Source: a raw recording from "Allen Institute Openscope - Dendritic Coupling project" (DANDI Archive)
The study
The project images layer 2/3 or layer 5 pyramidal neurons in visual cortex of awake mice, at two depths at once, to ask whether coupling between apical dendrites and somata depends on how well visual input matches predictions. Mice were habituated to Gabor sequences and natural movies, whose patterns were violated in later sessions.

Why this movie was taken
It is one excerpt of many sessions, not chosen for its content, and may be uneventful. Head-fixed male mouse 635489 (Cux2-CreERT2;Camk2a-tTA;Ai93, 161 days), free to run on a wheel; recorded speed is 0 cm/s throughout. Primary visual cortex, two-photon, GCaMP6f in layer 2/3 pyramidal neurons (brighter when calcium rises). Left: nominal 41 µm, aimed at apical dendrites, may include upper somata. Right: nominal 163 µm, aimed at cell bodies. Contrast is fixed but set separately per panel; bright cells can ghost at the same spot in the other panel. Clip 0 to 50.17 s, 160 frames, each averaging 3 raw frames (9.5 Hz), about 0.31 s apart; motion-corrected and denoised by the authors. Scale not recorded. Movies: 'Touch of Evil' reversed 0.7-9.7 s; 'flower' forward then reversed 10.7-19.8; 'worms' reversed then forward 20.8-29.8; 'worms' reversed 30.8-39.8; 'worms' forward then reversed 40.8-49.8; blank screen for 1 s between.

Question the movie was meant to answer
Which structures at each depth change brightness, when, and is there any relation to the movies, their direction or the other plane?

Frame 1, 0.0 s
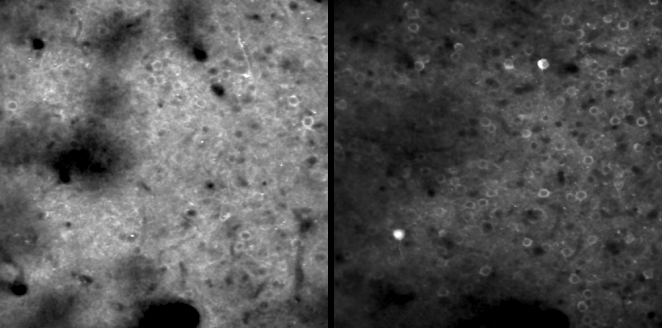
Layer 2/3 pyramidal neurons of primary visual cortex are sampled at two levels: the shallow plane crosses the neuropil where their apical tufts branch, and the deep plane crosses their cell bodies. In such neurons, somata receive mainly feedforward and local input, while tufts receive much of the feedback from higher areas. Spikes open voltage-gated calcium channels, and GCaMP6f reports the calcium rise within tens to hundreds of milliseconds, then decays over several hundred. The experiment asks whether tuft and soma signals rise together as natural movies play forward or reversed.

The mouse is stationary before a blank screen, 0.7 s before the first movie, and most cells look near rest. Deep somata appear as thin rings because GCaMP fills cytoplasm but is excluded from the nucleus. Two somata are filled and much brighter, one with a thin process; they may be firing, or may be overloaded with indicator that has entered the nucleus, and only their later behaviour can tell. The shallow plane is mostly a dense felt of unresolved processes with a few bright dendrite-like segments, but several ringed somata show it also reaches upper layer 2. Blood vessels, lacking indicator, are dark, and the broad blurred dark patches are probably shadows of surface vessels overhead.

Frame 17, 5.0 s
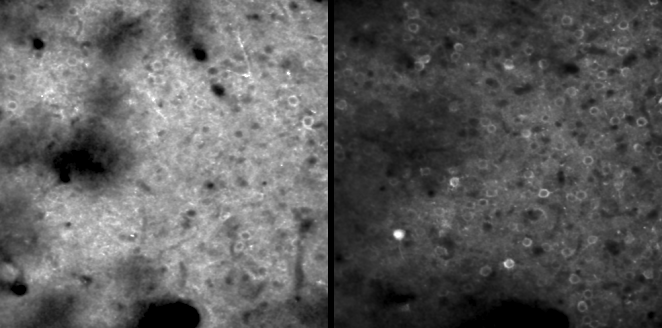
During the first seconds of the reversed film, the layer 2/3 network stays sparse: a few neurons at a time raise calcium, with no synchronous population response at movie onset. The two bright deep somata now separate. The upper one falls to an ordinary ring by 0.9 s, so it was probably finishing a spike burst that began before the movie. The lower one stays filled and bright, which favours indicator overload or chronically high calcium over a passing burst.

Other somata take brief turns: one deep cell at 0.9 s, another with a process from 2.8 to 3.5 s, a shallow soma from 3.8 to 4.1 s, and two more deep cells at 5.0 s. In the shallow plane, a patch beside a small vessel flares from 2.8 to 3.5 s without a bright deep soma beneath; the deep cell firing at the same time lies far to the side, so shared network input is likelier than a common dendrite.

A straight dendrite-like segment and a cluster of puncta light up at 5.0 s, having been indistinct at 4.1 s, while the neuropil of both planes brightens slightly. Back-propagating spikes or local dendritic calcium entry could explain the segment. Coincidence with the deep cells does not link them, because no connecting process is visible, and one presentation cannot show whether the film drove either.

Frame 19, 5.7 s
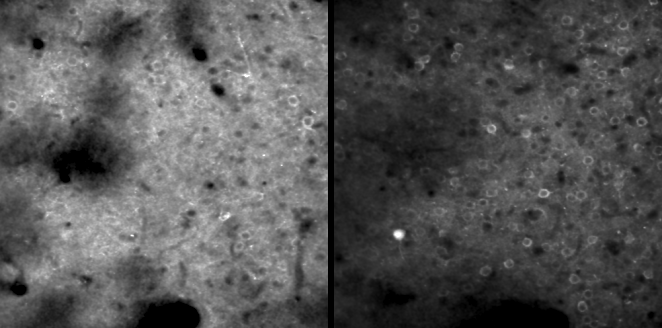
Activity passes to different neurons within about 0.7 s while the same film continues, consistent with sparse firing in layer 2/3. The two deep somata active at 5.0 s return to ordinary rings: the upper one is already dimmer at 5.4 s, whereas the lower one holds until then and fades by 5.7 s. Such fast falls fit brief spiking followed by calcium clearance. A third deep soma brightens only at 5.7 s. The constantly filled cell again does not change, further supporting indicator overload or chronically high calcium.

In the shallow plane, the straight dendrite-like segment has lost its signal by 5.4 s, so its calcium rise was brief. At 5.7 s a small irregular structure, perhaps a soma edge or dendritic branch, and an isolated punctum brighten instead. The newly active deep soma lies almost beneath the former segment, but lights up after it has dimmed and without it, so this pair gives no evidence of dendrite-soma coupling.

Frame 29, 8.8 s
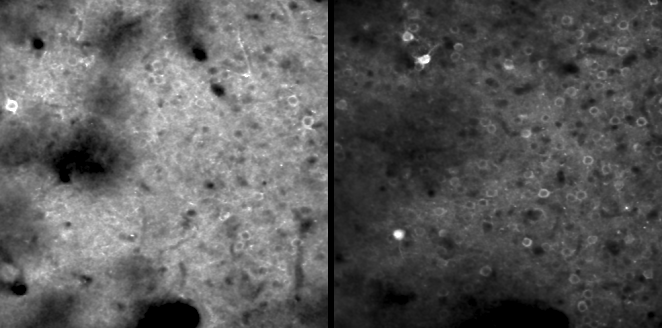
Sparse firing continues late in the reversed film and now includes one stronger, longer response. The deep cell active at 5.7 s is back to a ring by 6.3 s; another deep soma peaks near 7.9 s and fades by 8.8 s. In contrast, a deep neuron begins to brighten by 7.9 s and strengthens through 8.8 s, when its soma and a proximal process both shine, probably because repeated spikes add calcium faster than it is cleared and back-propagate into the dendrite. It is the cell that fired at 3.2 s. A neighbour joins by 8.8 s, as does a shallow soma still at rest at 8.2 s; its dark centre indicates cytoplasmic calcium rather than a nucleus filled with indicator.

In the shallow plane, a small irregular patch brightens directly over the strong deep cell, weakly and in step with it, as it did at 3.2 s. A faint copy in exactly that place is probably a ghost, so it does not demonstrate coupling. A short streak to its side is more interesting: it brightens at 8.2 s with the strong neuron and before the neighbour beneath it, and it also brightened at 3.2 s. The offset argues against ghosting of the strong cell, so the streak could be part of its apical tuft, although no connecting process is visible.

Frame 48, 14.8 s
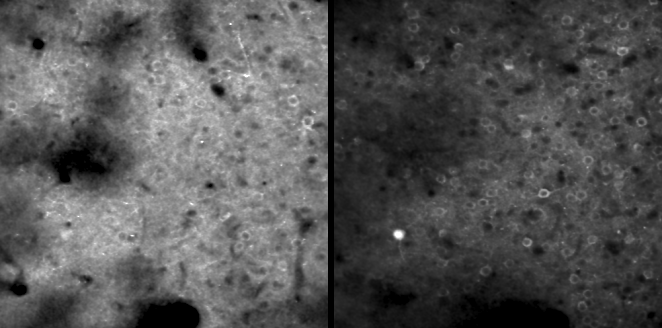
The layer 2/3 network falls almost quiet in the blank gap, then enters its busiest spell so far. From 10.7 to about 13 s, several to a dozen scattered deep neurons are bright in every frame, with many shallow structures, and the neuropil of both planes glows several percent brighter. Visual drive from the forward film could cause this, but the neuropil and the straight dendrite-like segment seen at 5.0 s begin to brighten by 10.4 s, before the film, so spontaneous recruitment may contribute. By 14.8 s the population is quiet again while the film continues.

One deep neuron gives the strongest response, in two bouts. It is bright by 11.0 s with opposing processes filled at 11.4 s, dims markedly by 12.0 s, refills from 12.3 to 13.3 s, returns to a ring by 13.9 s and is near rest at 14.8 s. It probably fired two spike bursts, with calcium partly clearing between them.

In the shallow plane, a ring appears exactly over this neuron and follows both bouts, brightest at 12.6 s. It is probably ghosting, which also weakens the dendritic reading of the 8.8 s patch. Another shallow soma flares as a thick ring from 12.0 to 13 s, and patches light beside a ringed soma and elsewhere. None has a bright deep cell beneath, so they probably reflect upper layer 2 neurons or separate dendrites.

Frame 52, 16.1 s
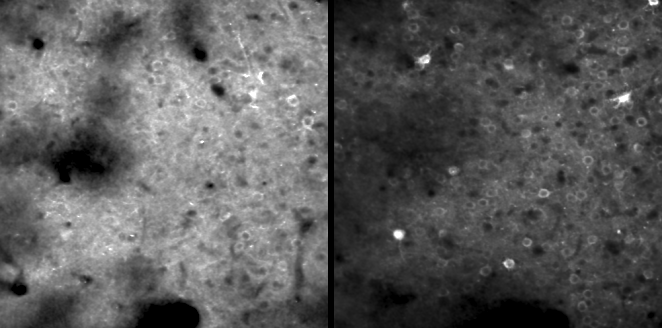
The filled deep neuron, steady until now, fires briefly, and then several other layer 2/3 neurons raise calcium together. At 15.1 s the filled cell's soma swells in brightness and its lower process shines, then both fade by 15.5 to 15.8 s, consistent with a short spike burst in a cell whose resting signal is already high. This comes before the film should turn from forward to reversed, near 15.25 s if its halves are equal.

By 16.1 s a denser cluster is active, though most cells stay near rest. It may respond to the change in motion direction; a single pass cannot separate this from scene content or spontaneous firing. A deep neuron brightens faintly at 15.5 s and strongly by 15.8 s, with several processes filled, consistent with a spike burst invading its dendrites. Others join at 16.1 s, one of them the neuron that fired at 3.2 and 8.8 s.

In the shallow plane, a crescent, a soma's edge or a curved dendrite, appears faintly at 15.5 s and strengthens by 15.8 s; a neighbouring patch, the one that flared at 3.2 s, follows. No bright deep cell lies directly beneath, so this is probably real local activity. The crescent rises in the same frames as the deep neuron to its side, but no connection is visible. The ringed soma above that neuron brightens at 16.1 s, probably through ghosting.

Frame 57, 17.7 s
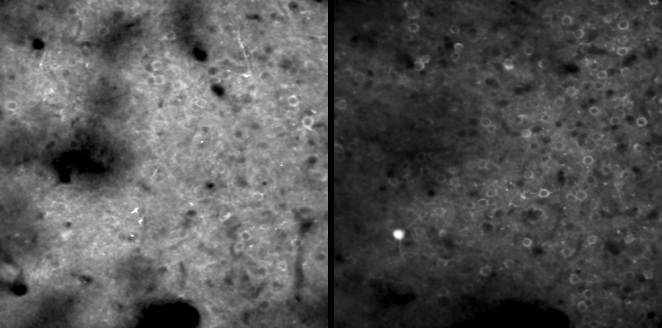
The cluster of activity around the expected reversal was a brief burst: most of its cells clear their calcium within about a second while the film continues, so any response to the change of direction was transient, not sustained. The two deep neurons with bright processes are still bright at 16.4 s, weaken sharply by 16.7 s and are near rest by 17.0 s, as expected once spiking stops. A third soma holds until 16.7 s before fading, and another lights only around 16.4 s. The constantly filled cell remains bright.

In the shallow plane, the crescent shrinks by 16.4 s and is gone by about 17.0 s, but the neighbouring patch lasts until 17.0 s and fades by 17.7 s. Their different decays suggest separate structures and give the patch no clear tie to the deep neuron beside it. The ringed soma above that neuron dims with it, again compatible with ghosting. A distant dendrite-like segment lights at 16.4 to 16.7 s, and two short ones at 17.7 s, without a bright soma beneath, so these are probably local dendritic signals or branches of cells outside the deep plane.

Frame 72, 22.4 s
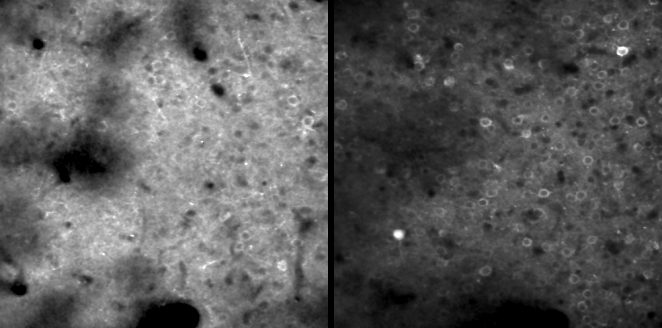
The layer 2/3 network quiets through the end of the reversed half and the blank gap, then sparse firing resumes with the new reversed film. The two short dendritic segments are already fading at 18.3 s and gone by 19.2 s, while a deep soma brightens only around 18.3 s. Few somata other than the filled cell stand out at 19.2 or 20.2 s.

The straight shallow segment that lit at 5.0 s and around 11 s then brightens again at 20.8 s and stays bright through 22.4 s; its rise is too close to film onset to call evoked. A deep soma lying nearly beneath brightens only at 22.4 s, so the segment's calcium was not simply an echo of that cell's firing.

One deep neuron shines strongly from 21.8 s, peaks at 22.1 s with short processes and is still bright at 22.4 s, probably a spike burst. A weak ring appears exactly above it at its peak, probably its ghost. Another deep soma is active from 20.8 to 22.1 s, and a few others brighten modestly at 22.4 s. Elsewhere, a shallow soma and a nearby dendrite-like segment light together without a bright soma beneath, probably local activity; whether they belong to one neuron is unresolved.

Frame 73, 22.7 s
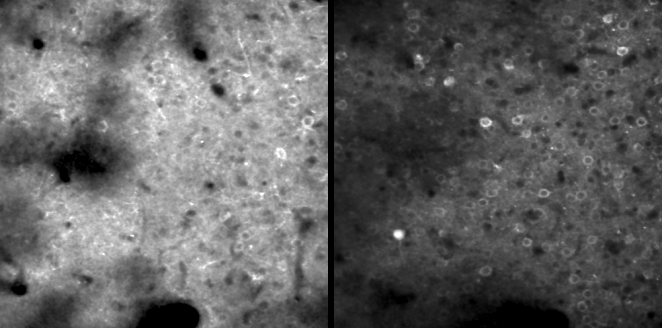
Activity surges across the layer 2/3 network for a single frame instead of merely passing between cells. Within 0.3 s the neuropil brightens to about 9% above its usual level in the shallow plane and 7% in the deep plane, and about a dozen deep and more than a dozen shallow structures are active at once. The filled cell hardly brightens, so this is not a change in illumination. A wave of shared input or arousal-linked synchrony could recruit many thin axons and dendrites together; elsewhere, neuropil signals in this layer are coherent over at least 200 µm [PMC5519560]. The reversed film is mid-course and its scene is unknown here, so a visual cause is untested.

Within the surge, the strong deep neuron with short processes is already falling back, while another deep soma near it brightens, as do others elsewhere. In the shallow plane, a soma indistinct at 22.4 s now shines as a thick ring. Its dark nucleus and fast rise suggest spiking, and with no bright deep cell beneath, it is probably a real upper layer 2 neuron rather than a ghost.

The straight segment strengthens together with the deep soma beside it. The offset and different shape argue against ghosting, but the segment was bright long before this soma and has lit in earlier films while the soma rested. In a surge that lifts so many structures, their joint rise is weak evidence for one neuron.

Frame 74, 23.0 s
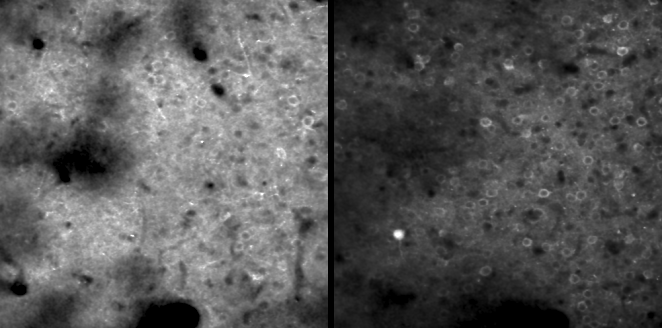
The surge is over within 0.3 s: the neuropil of both planes falls back close to its usual level and several neurons clear calcium together while the reversed film continues, with no strongly active soma replacing them in the deep plane. The deep soma that had just brightened falls back to a modest ring, its dimmer neighbour fades, and the pair active elsewhere is now near rest. Such a quick, shared fall fits a brief volley of spiking that has stopped; the filled cell is again unchanged.

In the shallow plane, the thick-ringed soma dims, and another soma, beside the large vessel shadow, shrinks to a faint arc. Neither had a bright deep cell beneath, so these were probably real, short upper layer 2 responses.

The straight segment beside the fading deep soma stays bright, most clearly at its lower end. Small dendrites usually clear calcium faster than somata, so this mismatch further weakens the pairing: the segment may belong to another neuron or carry its own local calcium entry. Elsewhere only a few shallow puncta brighten.

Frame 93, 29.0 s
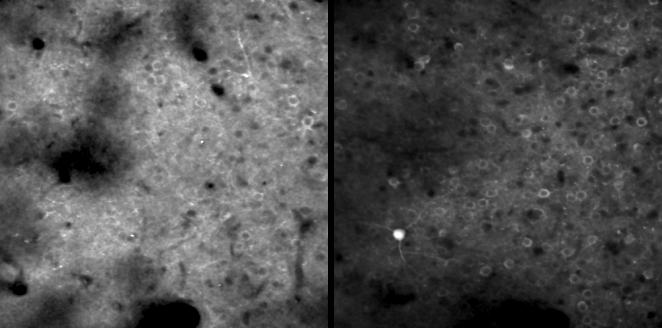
The filled deep neuron fires again, more strongly than at 15.1 s, after a cluster of other layer 2/3 cells. Its dendrites stay faint through 25.9 s; between 26.2 and 26.8 s several long, thin branches become clear and its soma brightens. They stay visible through 29.0 s, so this is a step followed by a plateau, probably maintained by further spikes or slow calcium clearance. It comes about a second after the expected turn to forward play near 25.3 s, a delay that one pass cannot interpret.

The cluster peaks at 25.6 to 26.2 s with up to ten deep neurons active, including the two with bright processes from the cluster at 16.1 s. A response to the turn is possible, but similar groups have formed without one. The shallow streak beside one of these neurons brightens with it at 26.2 s, as at 3.2 and 8.2 s, strengthening that pair as a dendrite-soma candidate. The crescent beside the other stays dark although its deep neighbour fires about as strongly as before; if they are one cell, somatic firing does not always fill that branch. The patch near the crescent flares from 25.6 s and peaks near 27.1 s.

Elsewhere in the shallow plane, a filled soma with branching processes flares at 24.9 s and is gone by 25.9 s, and a branched structure beside the large vessel shadow flares at 26.5 to 26.8 s, each without a matching deep soma directly beneath.

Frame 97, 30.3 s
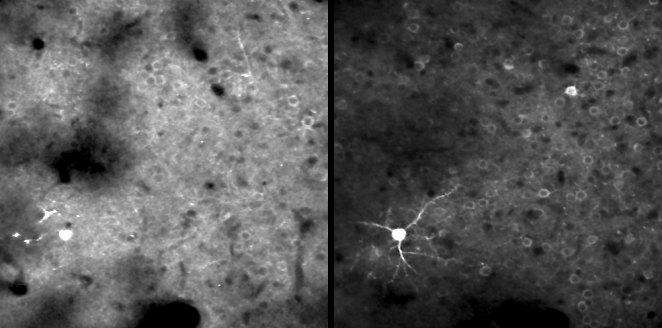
The bright deep neuron undergoes the strongest event so far, probably a high-frequency spike burst that floods its whole dendritic tree with calcium. Its dendrites strengthen at 29.3 s, fill abruptly by 29.7 s, when fine outer branches also shine, and hold through 30.0 s. By 30.3 s the thin branches are dimming while the soma and thick trunks stay bright, as expected if small branches, with more membrane per volume, clear calcium faster. The burst starts before the film ends at 29.8 s, so it is not a response to screen offset.

In the shallow plane, the filled spot exactly over this soma is probably a ghost. The irregular branches to its side match no bright deep structure, yet brighten and saturate with the burst. They are the best dendrite-soma candidate yet, plausibly this neuron's apical tuft, although no connecting trunk is visible and which compartment led is unresolved.

Another deep soma fires only at 30.3 s, in the blank gap; one event cannot separate an offset response from spontaneous activity.

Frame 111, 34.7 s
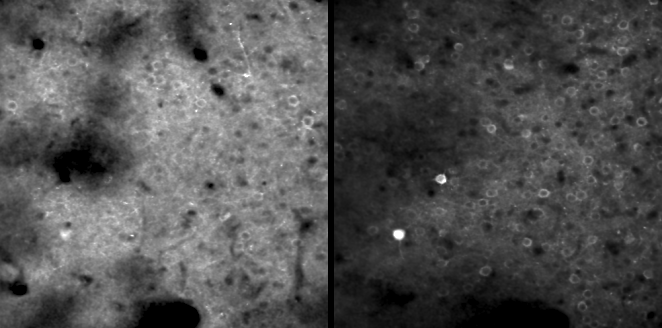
The large deep neuron stops bursting and clears its calcium over several seconds, straight through the onset of the reversed film at 30.8 s, with no visible renewed response. Its thinnest branches are nearly gone by 30.9 s, while the thicker dendrites fade gradually and only a faint lower process remains at 34.7 s, consistent with slower clearance in larger compartments. The soma still saturates the display, but its probable ghost in the shallow plane weakens steadily, so somatic calcium is probably falling too.

The shallow branches beside that ghost shrink by 30.9 s and are gone by 31.9 s. Having risen and fallen with the burst, they are now a stronger candidate for this neuron's tuft, though still without a visible trunk.

Sparse firing continues elsewhere. The deep soma active in the gap fades by 31.9 s; an immediate neighbour of the large neuron brightens at 33.1 s, a soma with a thin process at 34.1 s, and another peaks at 34.7 s. None has a clear shallow partner.

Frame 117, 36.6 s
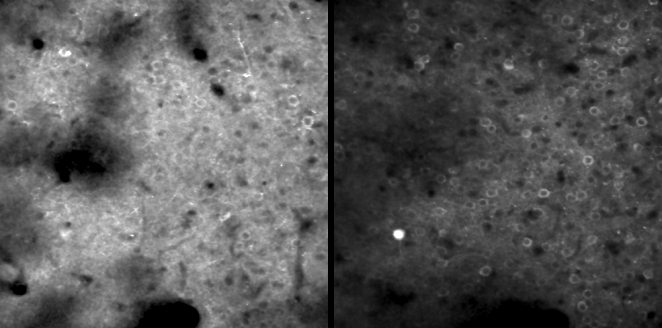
Layer 2/3 activity stays sparse and staggered while the film continues in one direction, so no change of direction accounts for these responses. The deep soma that peaked at 34.7 s weakens by 35.0 s and is near rest by 36.3 s, consistent with calcium clearing after a short spike burst. Another soma brightens modestly around 36.0 to 36.3 s, and a further ring strengthens by 36.6 s.

Part of the cluster seen near 16 s returns on a smaller scale. In the shallow plane, the former crescent lights at 35.7 s as a short streak, in the same frame as the deep neuron to its side; the nearby patch follows at 36.0 s, when the deep cell that fired with it before also brightens. All are weak again by 36.6 to 37 s. The crescent and its deep neighbour have now risen together twice, and their offset argues against ghosting, so they could be one neuron's branch and soma. But the crescent stayed dark when that neuron fired strongly at 25.9 s, so a shared network input remains as likely. Their return about 5.2 s into a film without a turn also weakens a direction-change explanation.

At 36.6 s a shallow soma lights within one frame, leaving its nucleus dark. With no bright deep cell beneath, it is probably a real upper layer 2 response. The large neuron's probable ghost stays weak, supporting continued somatic calcium clearance hidden by saturation.

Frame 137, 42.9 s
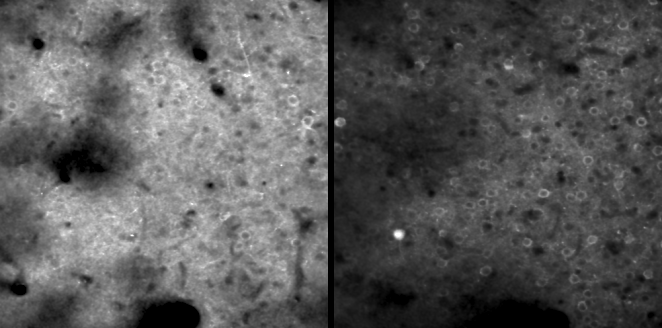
Layer 2/3 activity now moves from a brief dendritic event to a broader response that includes upper layer 2 cells. At 38.5 to 38.8 s, late in the reversed film, elongated shallow segments light while puncta and short irregular fragments brighten in the deep plane, among somata that stay near rest. All are gone by 39.8 s. Their different shapes and offset positions argue against ghosting; they could be branches of one neuron whose soma lies outside both planes, though separate cells could coincide.

The network is quiet early in the blank, but shallow neuropil is already bright at 40.4 s, before the forward film begins at 40.8 s, so the activity that follows need not be evoked. At 41.3 to 41.7 s a shallow soma beside a small vessel flares as a thick ring, and processes beside another ringed shallow soma shine. Neither has a bright deep cell beneath, so both are probably real upper layer 2 signals. Several deep somata follow by 41.7 to 42.3 s, suggesting brief spiking; most are near rest by 42.9 s, while one at the edge, active since 41.0 s, is still clearing calcium. A faint shallow patch directly over that cell comes and goes with it, as ghosting would.

The large neuron's soma returns to about its pre-burst brightness by 42 s, directly supporting calcium clearance over more than ten seconds.

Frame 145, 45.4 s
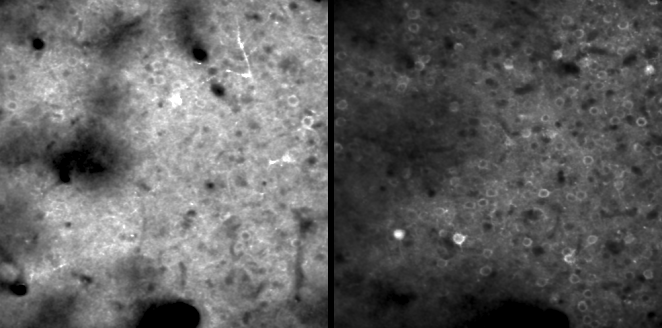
A neuron near a shallow vessel has a brief calcium event across much of its visible dendrite, and a network surge follows. Its angled dendrite, faintly bright at rest and steady through 44.5 s, flares within one frame at 44.8 s along with thin, beaded side branches. By 45.4 s the fine branches have nearly lost their signal while the thicker segment is still clearing, as in the large neuron's burst. Such simultaneous filling suggests a back-propagating spike burst or a dendritic calcium spike. No bright deep soma lies beneath, so ghosting is unlikely; its parent soma is probably outside the deep plane.

Deep activity is denser than usual. A first group of up to a dozen cells is active around 43.5 s, well before any turn, and two with short processes shine around 44.2 s. Then at 45.1 to 45.4 s about ten deep cells are active, among them a ringed soma beside the large neuron, and by 45.4 s the neuropil of both planes is 7 to 8% above its usual level, much like the surge at 22.7 s. The turn to reversed play is expected near 45.3 s; the surge is already under way at 45.1 s, so it starts too early to attribute to the turn.

A second shallow segment begins faintly at 45.1 s and spreads into a patch by 45.4 s, when another patch appears, again without a deep match.

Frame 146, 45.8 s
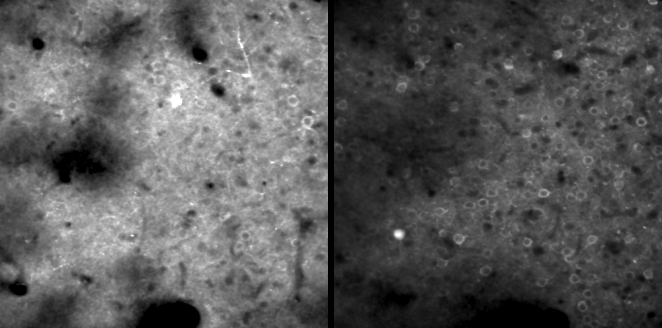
The second network surge subsides as fast as the first: about half a second after the expected turn to reversed play, calcium clears from several layer 2/3 neurons at once, the neuropil of both planes falls back near its usual level, and only a few cells take over. The ringed soma beside the large neuron, bright at 45.4 s, returns to an ordinary ring, and two other deep somata, one with a short process, also fade, as expected if brief spiking has stopped. Two others brighten modestly. In the flower film activity peaked about 0.9 s after the expected turn; here the peak coincides with it and is already ending, so the two do not share the delay expected of one response to reversed motion, though the films differ.

In the shallow plane, the angled dendrite keeps a signal along its main segment and at its lower end while its side branches lose theirs, further supporting faster clearance in thin processes. The second segment and its adjoining patch collapse almost completely, leaving a short streak. The other patch, in contrast, stays bright and fills in, with no bright deep soma directly beneath. Its different course suggests a separate neuron or local dendritic activity.

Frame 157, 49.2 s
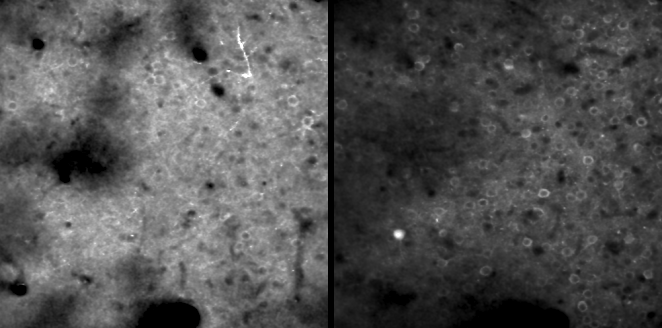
The layer 2/3 network has one more brief cluster, then quiets while the neuron with the angled shallow dendrite has a second, wider calcium event. The bright shallow patch collapses by 46.4 s, as two bright deep somata come to rest. At 46.7 to 47.0 s several deep somata brighten modestly, two of them cells that also fired near 42.0 s, and a small branched shallow structure beside the large vessel shadow flares, as it did at 26.5 s.

The angled dendrite stays close to its resting glow through 48.3 s. By 48.6 s its thick segment and beaded side branches flare, along with a detached oblique segment and thin branches farther to the side. By 49.2 s the fine branches have nearly cleared while the thick segment stays bright, repeating the earlier order. Such simultaneous filling suggests a spike burst or dendritic calcium spike spreading through one tree that leaves and re-enters the plane, though the pieces could belong to several neurons. A deep soma brightens from 48.3 s, a frame earlier, and fades by 49.2 s, but it lies well to the side and stayed at rest during the first flare, so it is probably not the parent.

If the film's halves mirror each other, these scenes also played near 42.0 s, when this dendrite was steady, arguing against scene content alone. The event also precedes film offset.

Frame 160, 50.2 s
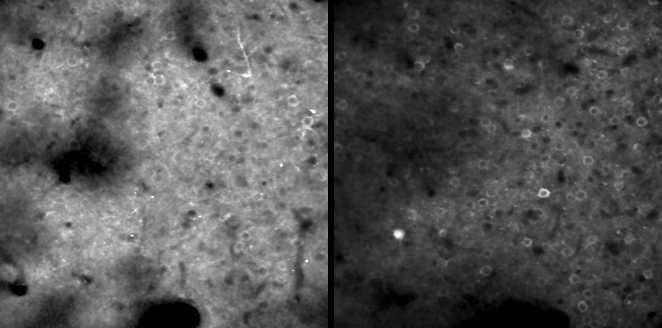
The angled dendrite finishes its second event while sparse activity moves to other layer 2/3 structures as the film gives way to the blank screen at 49.8 s. The detached oblique segment is almost gone by 49.5 s, but the main dendrite dims gradually and returns nearly to its resting glow by 50.2 s, again as expected if thicker processes clear calcium more slowly. The dendrite was already fading before the screen changed, so offset did not end the event.

In the shallow plane, scattered puncta and a small patch beside a ringed soma with processes brighten by 49.9 s, and another punctum follows at 50.2 s. They may be spines or short pieces of dendrite crossing the plane. One deep ringed soma also strengthens by 49.9 s and further by 50.2 s, probably through renewed spiking, with no matching signal directly above it. These rises begin too close to film offset, and the clip ends too soon, to tell an offset response from spontaneous activity.

